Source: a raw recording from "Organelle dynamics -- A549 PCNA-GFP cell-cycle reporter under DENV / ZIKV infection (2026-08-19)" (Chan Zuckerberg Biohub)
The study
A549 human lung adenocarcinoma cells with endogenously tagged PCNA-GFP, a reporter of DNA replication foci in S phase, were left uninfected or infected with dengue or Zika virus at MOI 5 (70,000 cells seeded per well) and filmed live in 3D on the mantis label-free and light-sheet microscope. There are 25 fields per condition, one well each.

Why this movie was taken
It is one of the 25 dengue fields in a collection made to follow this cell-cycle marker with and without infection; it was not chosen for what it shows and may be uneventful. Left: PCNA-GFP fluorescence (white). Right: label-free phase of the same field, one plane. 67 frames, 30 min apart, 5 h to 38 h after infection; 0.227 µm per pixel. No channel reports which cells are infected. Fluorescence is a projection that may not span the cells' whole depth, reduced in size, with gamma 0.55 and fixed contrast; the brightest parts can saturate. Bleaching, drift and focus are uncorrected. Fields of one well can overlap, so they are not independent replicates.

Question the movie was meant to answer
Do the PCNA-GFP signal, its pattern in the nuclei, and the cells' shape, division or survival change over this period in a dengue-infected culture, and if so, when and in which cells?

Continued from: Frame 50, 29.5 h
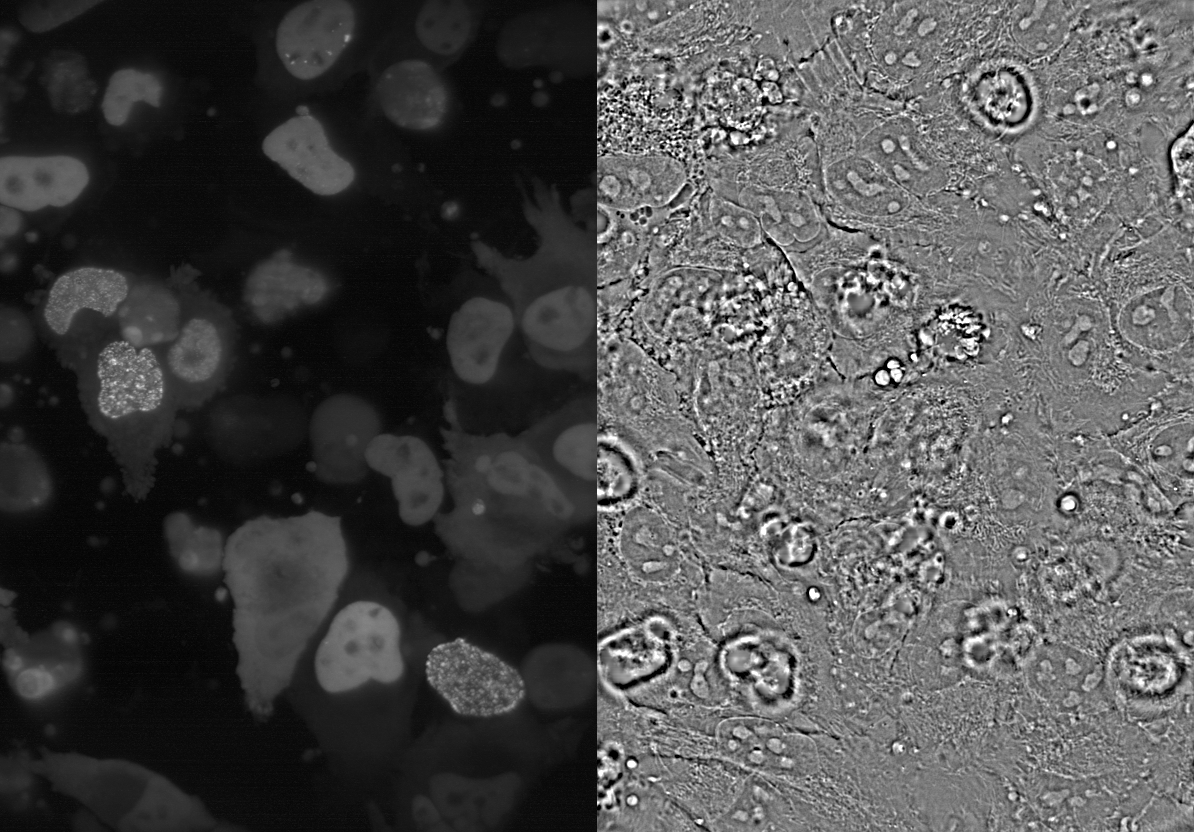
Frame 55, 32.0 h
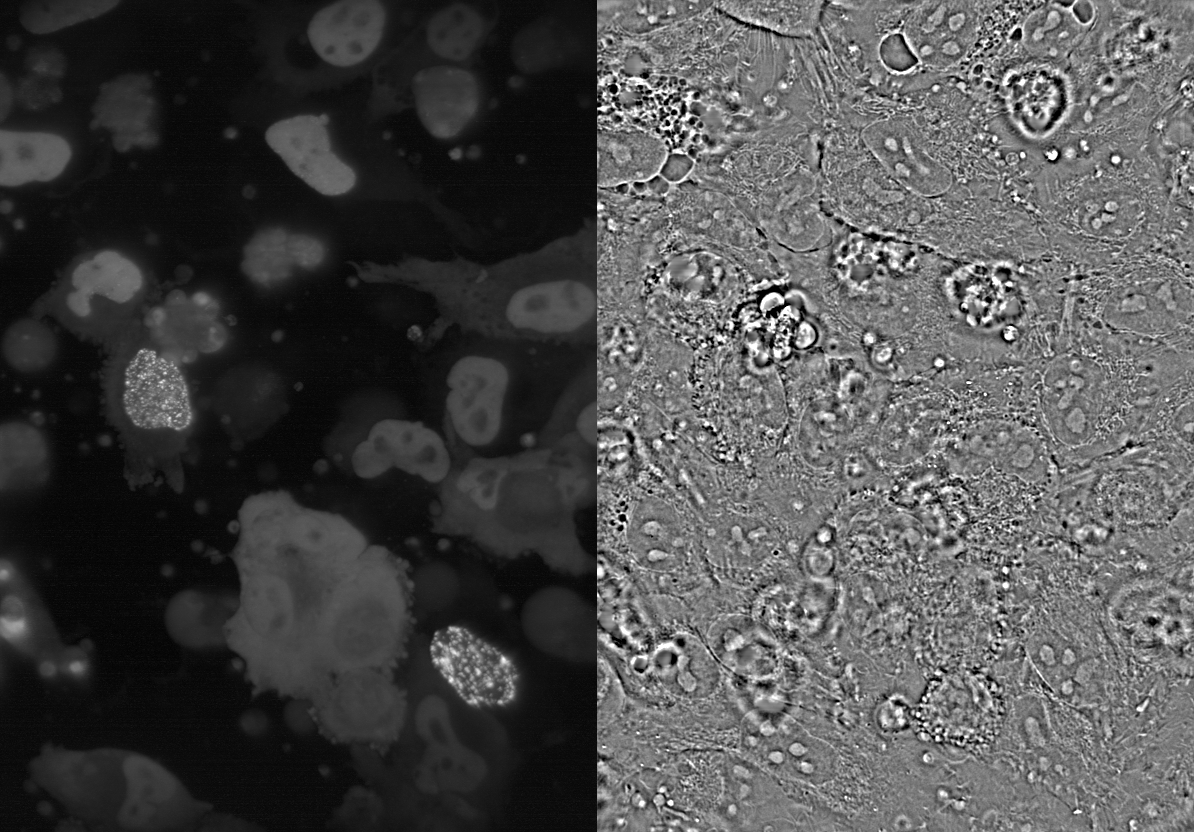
Infection-condition cells still complete S phase and divide, while another dies. In the lower pair, the nucleus that finished replication at 27.5 h enters mitosis at 31.0 h: its PCNA-GFP disperses as phase shows rounding with retraction fibres, then two blebbing bodies, probably daughters, by 31.5 h. Its G2 lasted about 3.5 h, arguing against a block in this cell. Its partner gathers PCNA into fewer, brighter foci, fitting late S. The top nucleus loses its last dots by 30.0 h, completing S.

In the left cluster, the round nucleus with weak foci at 29.5 h condenses by 30.0 h and fragments into blebs, so apoptosis probably struck during S. The crescent nucleus slowly fades to smooth by 31.0 h and becomes lobed. It shows no coarse late-S stage, so I cannot tell finished replication from stalled forks.

The suspected failed-cytokinesis cell respreads with faint nuclear outlines, but a new daughter overlaps it, so nuclear number stays uncertain. At upper left, cytoplasmic vacuoles enlarge into a foam, suggesting disturbed membrane compartments or degeneration; dengue is one possible cause.

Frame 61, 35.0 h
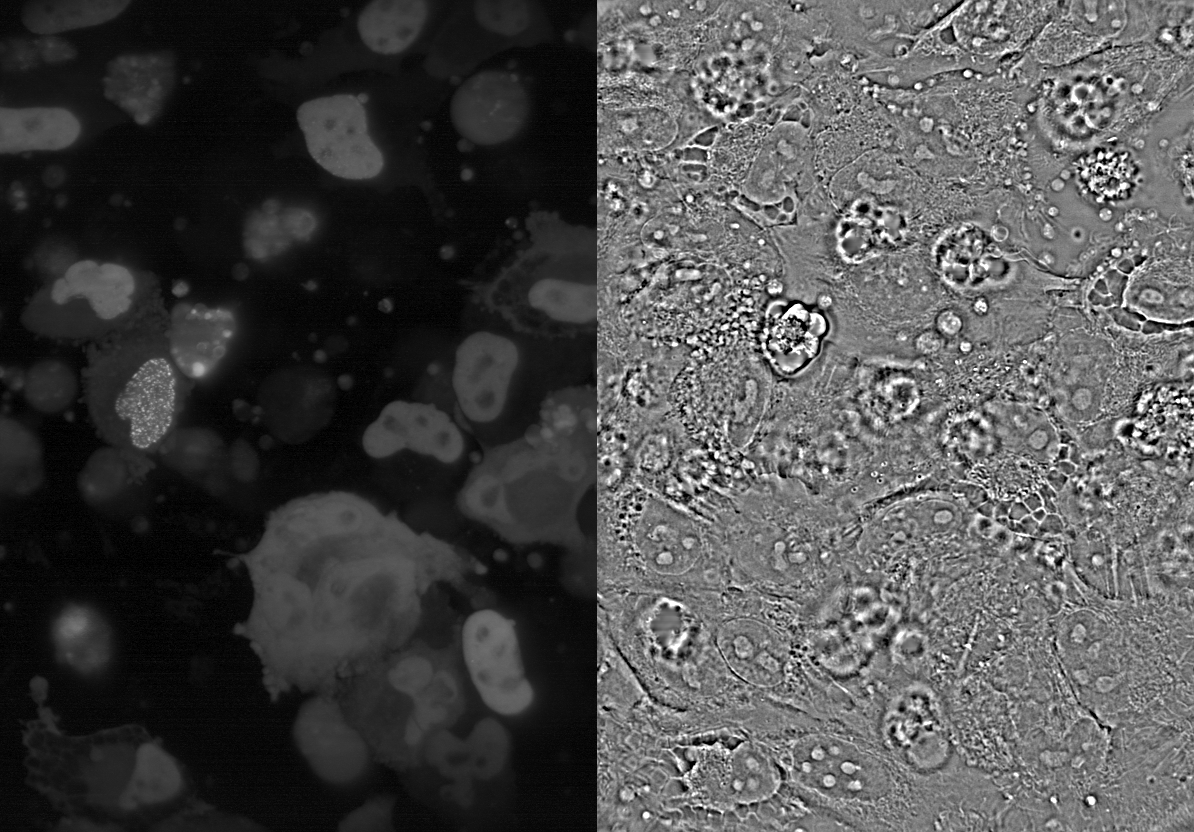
Vacuolation now spreads to several cells. From about 32.5 to 33.0 h, clear polygonal compartments like those seen earlier at upper left appear around cells at the right, including one with a bent nucleus, and later at the lower left. By 35.0 h the cytoplasmic PCNA-GFP of the right-edge and lower-left cells is lacy, because the vacuoles exclude it, yet their nuclei remain smooth and intact. Swollen ER or endosomes are probable sources. Zika virus can induce ER-derived vacuoles (PMC6971992), but neither origin nor infection is shown here. The upper-left foam becomes less obvious, so vacuolation may be reversible or partly out of plane.

The lower-right nucleus enlarges its foci at 33.0 h, keeps a few dots at 33.5 h and is smooth by 34.0 h, finishing S about 6.5 h after its partner. The notched left nucleus still carries fine foci, so my reading of progress toward late S was premature; replication may be slow.

An upper-right cell becomes a refractile, granular body by 33.0 h, and a smooth-nucleus cell at the right edge condenses and blebs between 34.0 and 35.0 h; both are probably dying. The suspected failed-cytokinesis cell stays spread, with PCNA still largely diffuse and more than one nuclear outline.

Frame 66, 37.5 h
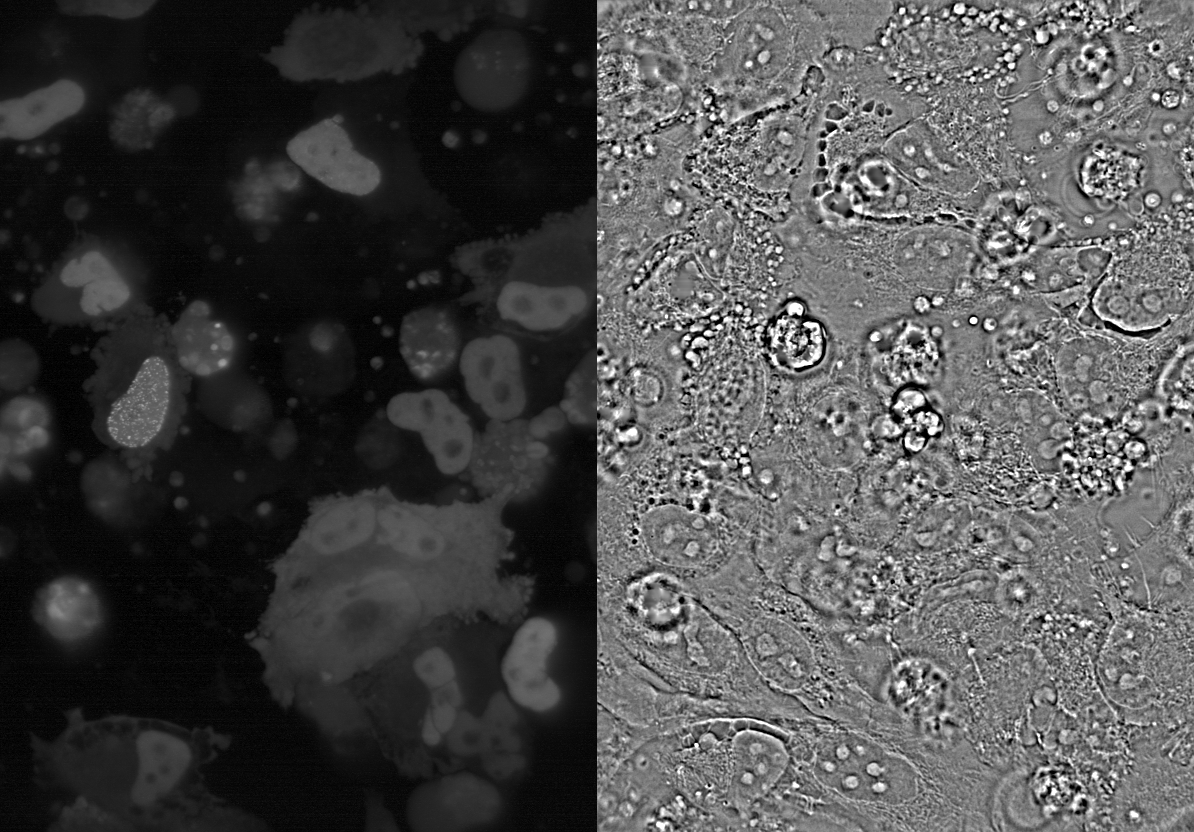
Death, division and recovery from vacuolation now occur side by side. The spread right-hand cell with diffuse PCNA-GFP stays intact until 37.0 h, then collapses within half an hour into dim fragments and a refractile, granular mass, fitting apoptosis. A GFP-dim central cell had blebbed similarly by 35.5 h, later compacting into smooth bodies.

At the top, a smooth-nucleus cell rounds at 35.5 h, about 5.5 h after its last foci, blebs at 36.0 h and flattens by 37.5 h with dispersed PCNA. Mitosis is likeliest, but I cannot confirm a second daughter. In contrast, the elongated left and irregular upper-right nuclei have stayed smooth and undivided for over ten hours since losing their foci, so a long G2 or arrest is possible there.

The upper-right and lower-left cells lose most of their lacy vacuoles while their nuclei stay intact, so vacuolation need not kill quickly, although the upper-left cell vacuolated at 26 h did die. New vacuoles appear in the upper-middle cell. The notched nucleus still replicates, but its foci thin out.

The suspected failed-cytokinesis region now shows at least three nuclear outlines, slowly refilling with PCNA; multinucleation and overlapping daughters remain inseparable. Neither infection nor a dengue-specific effect can be assigned from this field alone.

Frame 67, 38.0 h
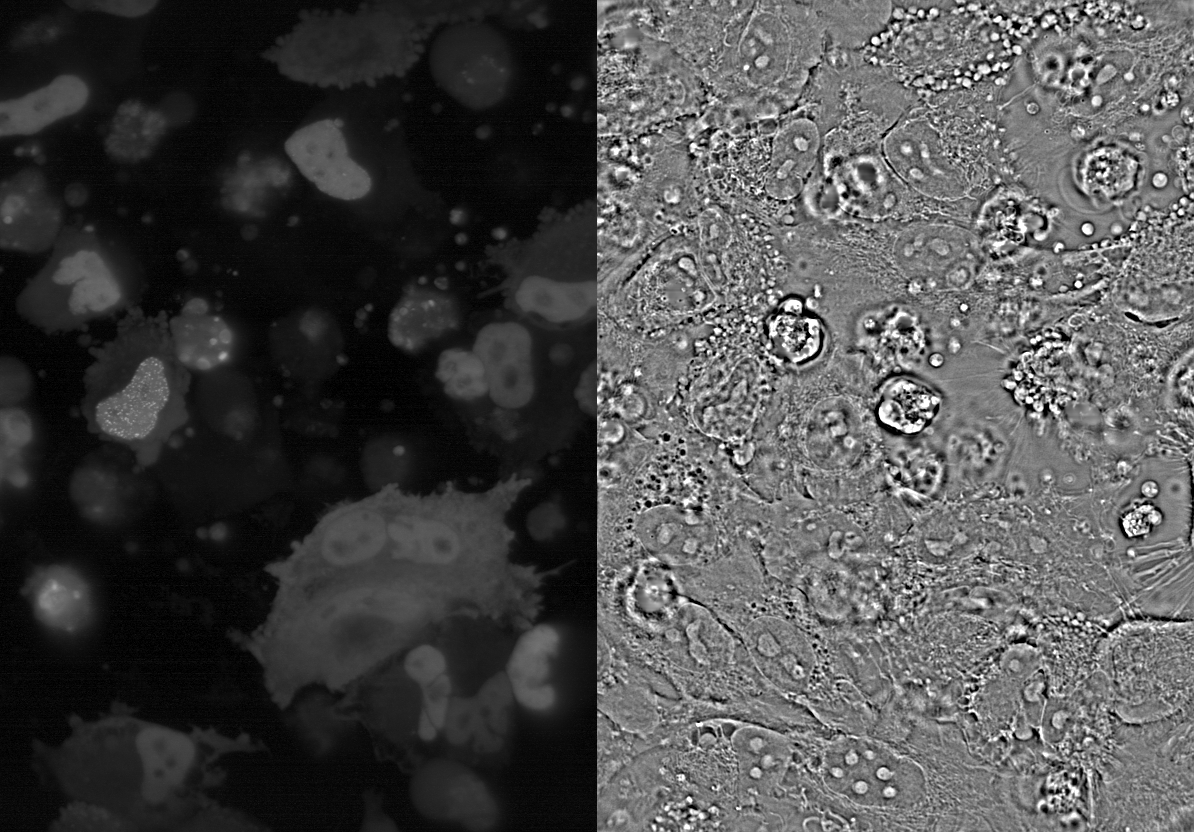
A smooth-nucleus cell right of centre dies within this half hour. At 37.5 h its bent nucleus is intact with clear nucleoli; by 38.0 h it has shrunk into a compact, lumpy body against its unchanged oval neighbour, while phase shows a refractile, blebbing mass and cleared space nearby. PCNA stays concentrated in the condensing nucleus rather than dispersing as in mitosis, so apoptosis is likelier, outside visible S phase. This cell was ringed by large vacuoles at 33 to 35 h, so losing them did not mean lasting recovery. The fragmented corpse beside it is mostly gone, probably detached.

The upper-middle cell loses most of its large vacuoles while its nucleus persists, again suggesting that vacuolation can reverse, although a shift in the imaged plane could contribute. The notched left nucleus keeps its fine PCNA foci, so its forks still look active. The multinucleate-looking region changes little.

The movie ends with replication persisting amid frequent death, especially after about 20 h. That timing fits late infection. Two uninfected fields from the neighbouring well, imaged the same way, show no comparable build-up of rounded, refractile cells, so illumination alone is an unlikely cause. Crowding or signals from dying neighbours could still contribute.

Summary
These A549 cells cycle out of step. PCNA-GFP forms foci when clamps load at replication forks, becomes smooth when S phase ends, and disperses when the nuclear envelope opens in mitosis. From 5 to about 15 h the attached layer is dominated by cycling. Cells enter and finish S, and several reach mitosis after a G2 of about 1.5 to 5 h, yielding daughters that refill their nuclei with PCNA.

The first clear deaths come at 15.5 to 16.5 h, in two upper-left neighbours. Losses become frequent after about 20 h, as cells retract, bleb and fragment within roughly an hour, fitting apoptosis. They include cells with active foci, cells whose foci had just faded, and smooth-nucleus cells, so death is not confined to one phase. Mitosis becomes less apparent but still occurs at 20.5, 23.5, 28 and 31 h, and probably at 35.5 h. Large vacuoles appear first in one upper-left cell at about 26 h, which dies by 29.5 h, and in several others from 32.5 h. By 38 h rounded corpses and gaps surround spread survivors, and one notched nucleus still holds replication foci.

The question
The movie answers partly. Survival clearly changes: the share of the phase image with strongly refractile texture rises from about 3% at 5 h to 19% at 38 h. In two uninfected fields of a neighbouring well it never exceeds 4%, a second dengue field rises like this one, and a Zika field rises later. The death is therefore probably linked to infection, not to imaging alone, although each condition is a single well. In another study, dengue-infected A549 cells looked like mock cells at 28 h (PMC3966871), so timing differs between systems.

PCNA patterns change throughout, and fewer nuclei carry foci late (roughly half early, under a quarter after 32 h). Bleaching does not explain this, because smooth nuclei keep their brightness. I see no uniform cycle arrest, but two nuclei stay smooth and undivided for 11 to 12 h after losing their foci. One control nucleus also stays undivided that long, so this is not specific. The movie cannot say which cells were infected.

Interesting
Fading foci before death: nuclei that went on to divide, and all twelve measured S-phase exits in the uninfected fields, gathered PCNA into coarse late-S foci first. Here seven nuclei faded from fine foci instead, and five of them died. Two regained foci after one to two hours before dying. Mild replication stress by hydroxyurea suppresses mid- and late-S patterns (PMC3447815), so stalled forks are possible; early apoptosis is the alternative. Confidence is moderate. Test with EdU pulses, γH2AX and an infection marker.

S-phase length: several nuclei replicate for 14 to 17 h, but uninfected nuclei take 15 to 17 h, so this is ordinary here. Only the notched left nucleus, from 18 h to beyond 38 h, looks unusually slow. Test with more matched tracks and DNA-fibre assays.

Impaired mitotic exit: one cell forms a metaphase plate at 23.5 h and pinches, then re-forms one body with diffuse PCNA and apparently two nuclei that refill slowly by 38 h. Failed cytokinesis is likely. A daughter from another division overlaps it, so confidence is moderate. Dengue-infected A549 cells lose cytokinesis proteins such as anillin and RACGAP1 (PMC3966871), but infection is unshown here. Test with lamin, DNA and membrane reporters in full 3D.

Vacuolation: several cells form vacuoles that exclude PCNA. Two lose most of them and survive to the end, but two others die within about three to five hours. Swollen ER, endosomes or macropinosomes are candidates. I am fairly sure of the vacuoles, less of their recovery. Test with organelle markers, dextran uptake and viral-protein staining.

